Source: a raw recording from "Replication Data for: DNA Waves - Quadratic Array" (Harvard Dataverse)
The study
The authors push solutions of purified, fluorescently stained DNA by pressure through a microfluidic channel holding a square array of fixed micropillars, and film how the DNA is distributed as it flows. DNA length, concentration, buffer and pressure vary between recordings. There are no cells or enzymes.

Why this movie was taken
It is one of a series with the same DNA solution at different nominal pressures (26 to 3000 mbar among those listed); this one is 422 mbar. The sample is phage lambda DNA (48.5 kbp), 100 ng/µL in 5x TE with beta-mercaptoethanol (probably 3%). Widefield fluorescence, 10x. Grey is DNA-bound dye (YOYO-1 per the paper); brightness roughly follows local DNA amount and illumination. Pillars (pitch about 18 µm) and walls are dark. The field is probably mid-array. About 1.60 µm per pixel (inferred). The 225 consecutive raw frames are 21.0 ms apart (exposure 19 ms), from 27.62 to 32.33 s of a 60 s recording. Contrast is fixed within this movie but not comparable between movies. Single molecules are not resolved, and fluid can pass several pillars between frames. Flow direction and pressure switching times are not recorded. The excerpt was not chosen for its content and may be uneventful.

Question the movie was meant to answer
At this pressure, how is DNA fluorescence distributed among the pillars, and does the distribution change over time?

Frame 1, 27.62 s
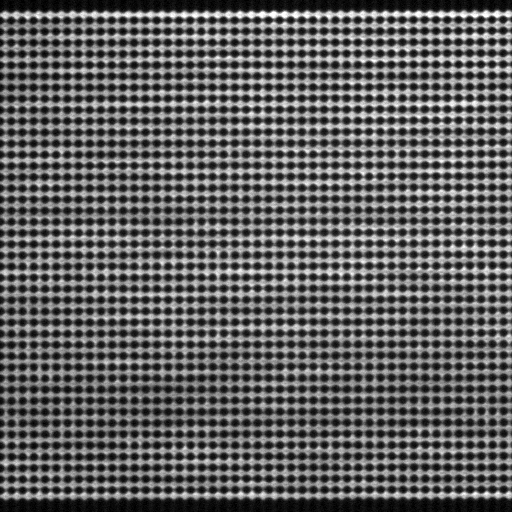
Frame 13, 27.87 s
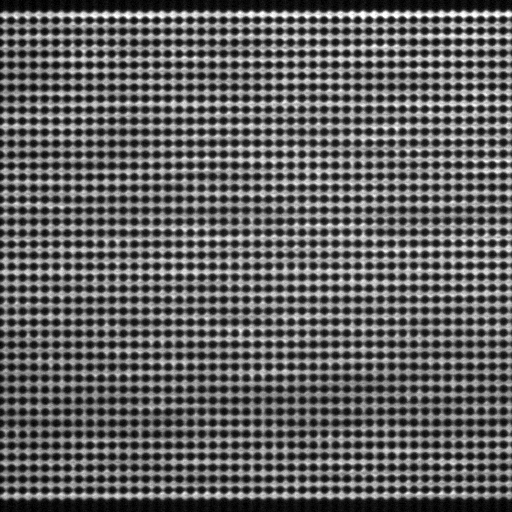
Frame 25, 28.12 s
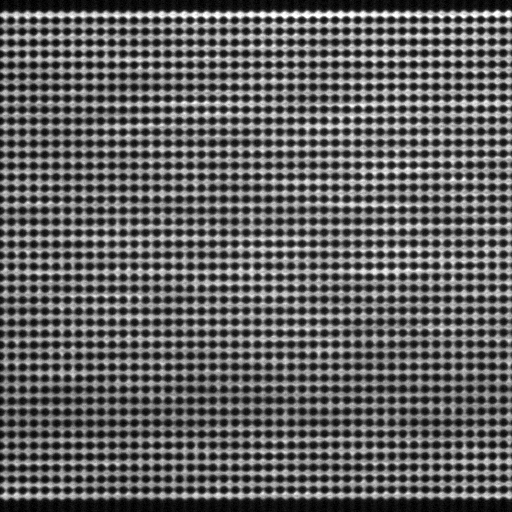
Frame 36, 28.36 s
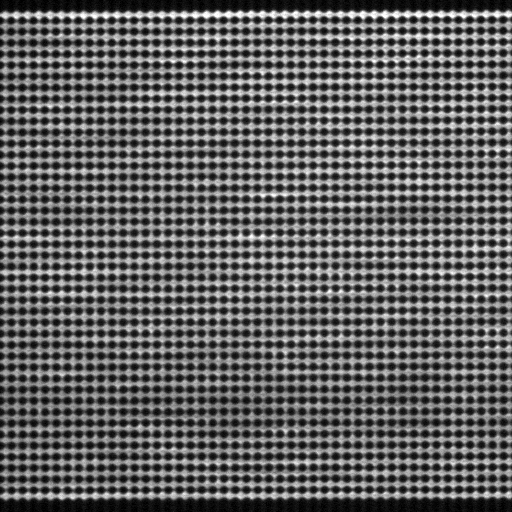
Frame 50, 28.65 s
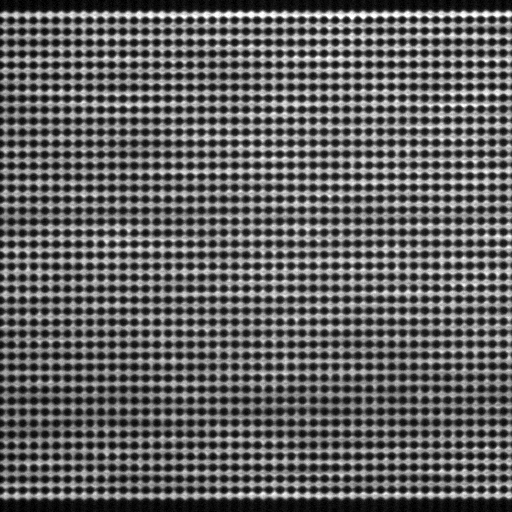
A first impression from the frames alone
Lane travel per frame nearly equals the gap-pattern spacing, so the upstream creep could be stroboscopic. From the measured values, lane DNA at 4.1-4.3 mm/s moves about 86-90 µm (about five pillars) per 21 ms frame, close to the pattern spacing. A 95-100 µm pattern carried downstream at lane speed would fall short by one spacing per frame and appear to creep upstream at roughly 0.2-0.6 mm/s, which includes the reported speed. The true frequency could then be near 44 Hz rather than 3.3 Hz. The notes' argument that the two motions differ in speed and direction does not exclude this. Against it, a 19 ms exposure would cut a 44 Hz sinusoid to about a fifth of its contrast, so pockets 40% above average are hard to obtain this way; a weaker part of the wave still could be. Faster upper lanes would blur more, so aliasing might also explain part of the lower-half bias.

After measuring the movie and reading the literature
Upstream-creeping DNA pattern is probably not a strobe illusion
Bright DNA patches between pillars appear to creep against the flow, and this is probably real rather than a fast pattern seen stroboscopically: the flow is too slow for the illusion, and a matching slow wave at half the rate is locked to it in the open lanes.

DNA pushed through a square pillar array collects in the gaps between successive pillars. In the lower half of this movie the gap pockets brighten and dim so that the pattern seems to creep upstream. The first reader asked whether this is a wagon-wheel illusion: lane DNA moves nearly one pattern spacing per frame.

What cannot be settled comes first. No movie at another frame rate and this pressure is available. Several tests that seem to refute an illusion are weaker than they look. Pockets are sharp, stay put between frames and have a shallow spectral ridge, but a synthetic mixture of in-place flicker and a single-wavelength pattern carried at 4.59 mm/s reproduces all three. They exclude only a broad-band carried texture, which was absent in 21 of 21 rows.

The creep itself is present: 104 µm, 3.39 Hz, 0.35 mm/s, upstream-dominated in 24 of 24 rows and stable in 3 of 3 time thirds.

Two results still speak against the carried alias. First, the numbers miss. Lane DNA moves at 3.5-4.3 mm/s in most estimates (one weak estimate reaches 4.56), and patterns carried at 4.1-4.23 mm/s fold to 6.6-8.2 Hz. Second, lanes carry a wave at half the gap's frequency and wavenumber, with neighbouring lanes in antiphase. Its square is phase-locked to the gap wave in 20 of 20 lower rows, above each row's own null, in both halves of the movie. No single carried speed near the measured flow gives both components; about 9.6 mm/s would, but exposure would then pass only about 13-14% of the signal, implying impossible amplitudes in its strongest part (inference).

In-place flicker at 46/92 Hz is unlikely for the same reason, though sparse pulses are not excluded. Moiré is unlikely: jitter is 0.003-0.014 pixel and the same lattice at 26 mbar shows no peak. Frames are consecutive raw ones in the main movie, so averaging did not make the pattern; the excerpt is only 4.7 s.

The ridge was found in 0 of 4 other movies, and the coupling in at most 5 of 20 rows elsewhere. I infer, but have not seen, a zig-zag exchange between lanes that fills each gap twice per cycle.

The nearest opened paper, PMC10893274, reports synchronised switching and suggests counter-propagating waves in such arrays; the source paper was not readable. The stroboscopic reading is probably wrong (about 0.87 for a real slow wave). Shorter strobed exposures at another frame rate would settle it.

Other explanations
1. Carried at lane speed, aliased (first reader's idea): about 5%. For: travel per frame is within about 10-30% of the spacing; a narrow-band version at 4.59 mm/s passes my sharpness, persistence and ridge tests. Against: speed mismatch; no account of the half-frequency lane wave locked in 20 of 20 rows.

2. Carried at about 9.6 mm/s, lane folded once and gap twice: about 3%. For: preserves the k, 2k and f, 2f relation. Against: no measured lane texture moves so fast; exposure passes only 0.14 at 46 Hz and 0.13 (inverted) at 92 Hz, so the gap wave's median amplitude 0.11 and 95th percentile 0.22 would imply about 0.85 and 1.7 of the mean, impossible for a sinusoid in the strongest part.

3. In-place fast oscillation, aliased: about 3%. For: ridge tests cannot see it. Against: at 44 Hz, implied amplitudes 0.6 median, 1.2 at the 95th percentile, 2.0 maximum, although sparse bright pulses escape this limit; quadratic locking to the lane wave leaves only the 46/92 Hz pair (inference), which is attenuated more.

4. Moiré, vibration or averaging: about 2%. For: the 11.18 px pitch beats with the pixel grid at about 5.5 pitches (98 µm). Against: x and y jitter 0.003 and 0.014 px; the same lattice at 26 mbar has no peak at this k; the phase travels.

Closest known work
Nearest: PMC10893274 (opened, passages). Same: lambda DNA, quadratic array, vortex build-up and shedding, 'flow synchronization that switches between two directions', wave scales about 300 µm along and 150 µm across the flow at high flow; suggests time-averaged patterns could come from 'interfering counter-propagating waves' and cites upstream elastic waves from a cylinder (Qin et al.). Left as new, if real: a half-frequency antiphase lane wave phase-locked to a gap wave, both with upstream phase; not found in the passages read.

PMC10603618 (opened, passages). Same: DNA waves, vortex accumulation then washing, a frequency peak near 1 Hz. Differs: triangular pillars, 36 µm pitch.

PMC6368571 (opened, passages). Elastic waves between two obstacles with a measured speed. Differs: dilute polyacrylamide, millimetre spacing, velocity signal.

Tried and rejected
Sharpness, zero-shift persistence and ridge slope were first taken as decisive; synthetic mixtures showed they exclude only broad-band carried patterns. Local phase-gradient regression: observed df/dk -0.13 (95% -0.19 to -0.04); carried synthetics ranged from about -1.2 to +1.3 and real-wave synthetics gave 0.02-0.32, so not diagnostic. A folded-line velocity scan of lanes was dominated by the slow wave in the lower half, so speed came from high-passed full-resolution correlation (a check failed on an edge case). Lane speed at 1500-3000 mbar is ambiguous, so 'alias should change with pressure' is inconclusive. Temporal subsampling cannot unfold an alias of the recorded rate and was not used. The 1500 mbar antiphase lane component (up/down 4.3, upper half) is unstable and at its null level, so not counted as a repeat.

